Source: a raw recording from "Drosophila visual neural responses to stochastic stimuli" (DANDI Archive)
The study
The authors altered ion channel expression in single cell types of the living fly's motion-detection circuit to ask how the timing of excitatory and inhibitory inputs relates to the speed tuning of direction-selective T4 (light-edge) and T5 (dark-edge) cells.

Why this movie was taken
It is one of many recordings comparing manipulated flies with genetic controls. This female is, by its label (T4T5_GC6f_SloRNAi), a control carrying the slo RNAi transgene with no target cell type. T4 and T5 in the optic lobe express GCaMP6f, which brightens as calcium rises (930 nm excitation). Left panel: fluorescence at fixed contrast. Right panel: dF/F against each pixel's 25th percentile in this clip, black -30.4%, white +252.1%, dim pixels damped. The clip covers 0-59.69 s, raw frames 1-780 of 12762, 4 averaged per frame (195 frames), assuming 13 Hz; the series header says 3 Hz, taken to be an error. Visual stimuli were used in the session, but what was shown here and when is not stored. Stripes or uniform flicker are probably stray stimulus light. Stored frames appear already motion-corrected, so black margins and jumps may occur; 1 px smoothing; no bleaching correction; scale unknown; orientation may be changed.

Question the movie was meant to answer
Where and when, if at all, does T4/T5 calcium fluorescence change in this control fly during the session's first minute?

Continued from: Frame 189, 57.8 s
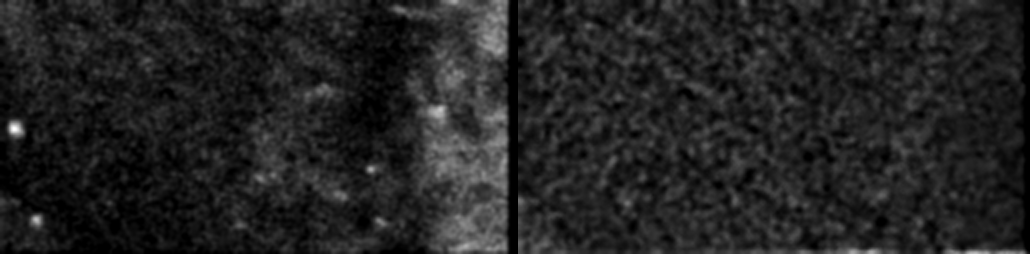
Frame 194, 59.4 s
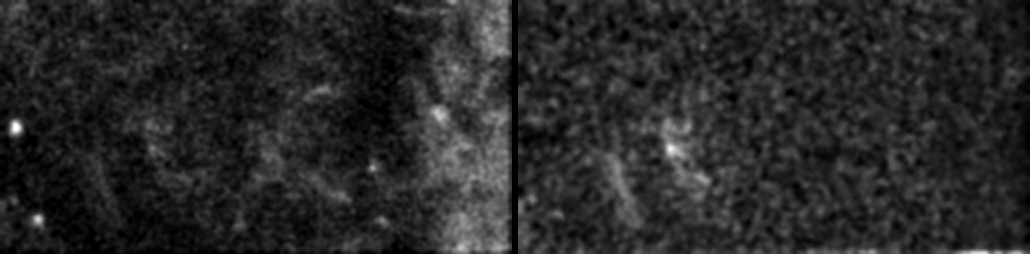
The T4/T5 neurites begin another strong response, repeating the opening of the first sweep. Calcium is at baseline through 58.5 s, and only faint patches appear at the lower margin by 58.8 s. At 59.1 s a branched group with a bright punctum is active near that margin. By 59.4 s the punctum has faded and a forked process glows farther in, while a separate elongated streak lights up nearer the small spots. Raw fluorescence rises at both later sites, and the landmark spots barely move.

The same order in the same strip, including the detached streak, occurred at 10.8-11.4 s. A light edge moving in the first direction has probably returned about 48 s later on the assumed clock, recruiting many of the same cells. This repeat makes a chance focus change a weaker explanation for the first sweep, though the clip ends too soon to show a full crossing.

The structure beside the smaller spot has risen again just before the front, as the background climbs, now for the third time. Responding neurites across the fibre zone therefore explain it better than drifting tissue. The dense band stays quiet.

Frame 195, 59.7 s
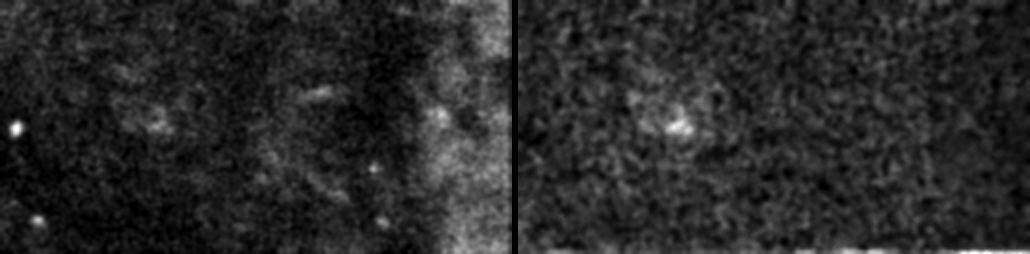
The T4/T5 response advances another step away from the lower margin, as the first sweep did, before the clip ends. The streak and the forked process's core fall to near baseline, while calcium is now highest in a two-lobed site overlapping the fork's outer limbs, which were only weakly active at 59.4 s. Fainter patches rise beyond it, and raw fluorescence brightens at these sites. The landmark spots hold still, so neighbouring cells are probably again recruited in turn by an edge. About 80% of the area active in this response was also active in the first sweep, but under a tenth in the opposite one, so the same strip is again serving the same direction. The streak's loss is steep for GCaMP6f, and the quiet dense band's texture shifts, so a focus change may contribute.

Across this minute, sweeps begin near 11, 23, 33.5, 46 and 59 s on the assumed clock. The first two run one way, the next two the other, and the last the first way again. The strong ones fall as the background brightens and the weak ones as it dims. That pattern fits light and dark edges shown in alternation far better than spontaneous activity, though the stimulus is not stored. One control fly cannot show what slo contributes.

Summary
T4 and T5 cells compare inputs from neighbouring points in visual space, known from other work to arrive with different delays. T4 responds to light edges and T5 to dark ones (PMC5582866). Motion in the preferred direction depolarizes them, calcium enters, and GCaMP6f brightens. Neighbouring cells view neighbouring points, so a moving edge should activate them in turn.

On the assumed clock, a structure beside the smaller spot responded from about 9.2 s. From 10.8 to 12.9 s activity crossed the dim neuropil between the isolated spot and the fainter patch, moving away from the lower margin. A weak sweep repeated that path at 23.1-24.6 s. From 33.5 to 35.4 s a strong sweep ran the opposite way, in a neighbouring strip nearer the dense band, and a weak one followed it at 46.2-47.4 s. From 58.8 s the first sweep began again in its own strip and was still advancing at the end. Between sweeps calcium returned to baseline. The dense band, probably cell bodies, stayed quiet except for one cell-sized profile that rose by about 55% at 33.8 s and decayed over about a second. Small brain movements continued, but the landmark spots moved far less than the activity. The isolated spot's slow fall is probably bleaching.

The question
The movie answers this largely. Calcium changes in two adjacent strips of dim neuropil and in a structure across the fibre zone, at 9-13, 23-25, 33-36, 46-47 s and from about 58 s. Frames at 12.0 and 34.8 s show the two strips; 28.9 and 43.1 s show rest. The stimulus is not stored, but the background, unlabelled gap included, brightens at about 9-15, 33-38 and from 57 s and dims at 20-26 and 45-50 s. It does so at the same times in five other recordings of this set, in which the strongest responses also cluster near 11-14 and 33-35 s. It is therefore probably stray display light, and the responses are probably stimulus-locked. Strong sweeps during brightening suggest T4, and weak ones during dimming suggest T5; this is an inference. Which lobula plate layers these are remains a guess, and the disputed frame rate leaves absolute times uncertain. One control fly cannot show what slo contributes.

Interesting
1. Each direction has its own strip. Only about 17% of the area of the second strong sweep was active in the first, whereas the final sweep shares about 80% of its area with the first. Oppositely tuned subtypes ending in adjacent layers, probably 1 and 2, would give this; two other recordings of the set show similar adjacent strips. Separation is fairly certain, layer identity moderately so. Test with subtype-specific GCaMP and edges in known directions.

2. Sweeps during dimming are much weaker here than those during brightening, yet some other flies in the set respond clearly to both. The plane may hold more T4 than T5 terminals, or dark edges may suit these cells less. Confidence is moderate to low. Test by recording stimulus timing with light and dark edges at several depths.

3. The structure beside the smaller spot brightens during each brightening and peaks before or during the strong sweeps, but shows no clear rise during dimming. It could be T4 dendrites in the medulla, with the strips being the axon terminals of such cells. Responding neurites are likely; compartment is a guess. Test with anatomical markers and volumetric imaging.

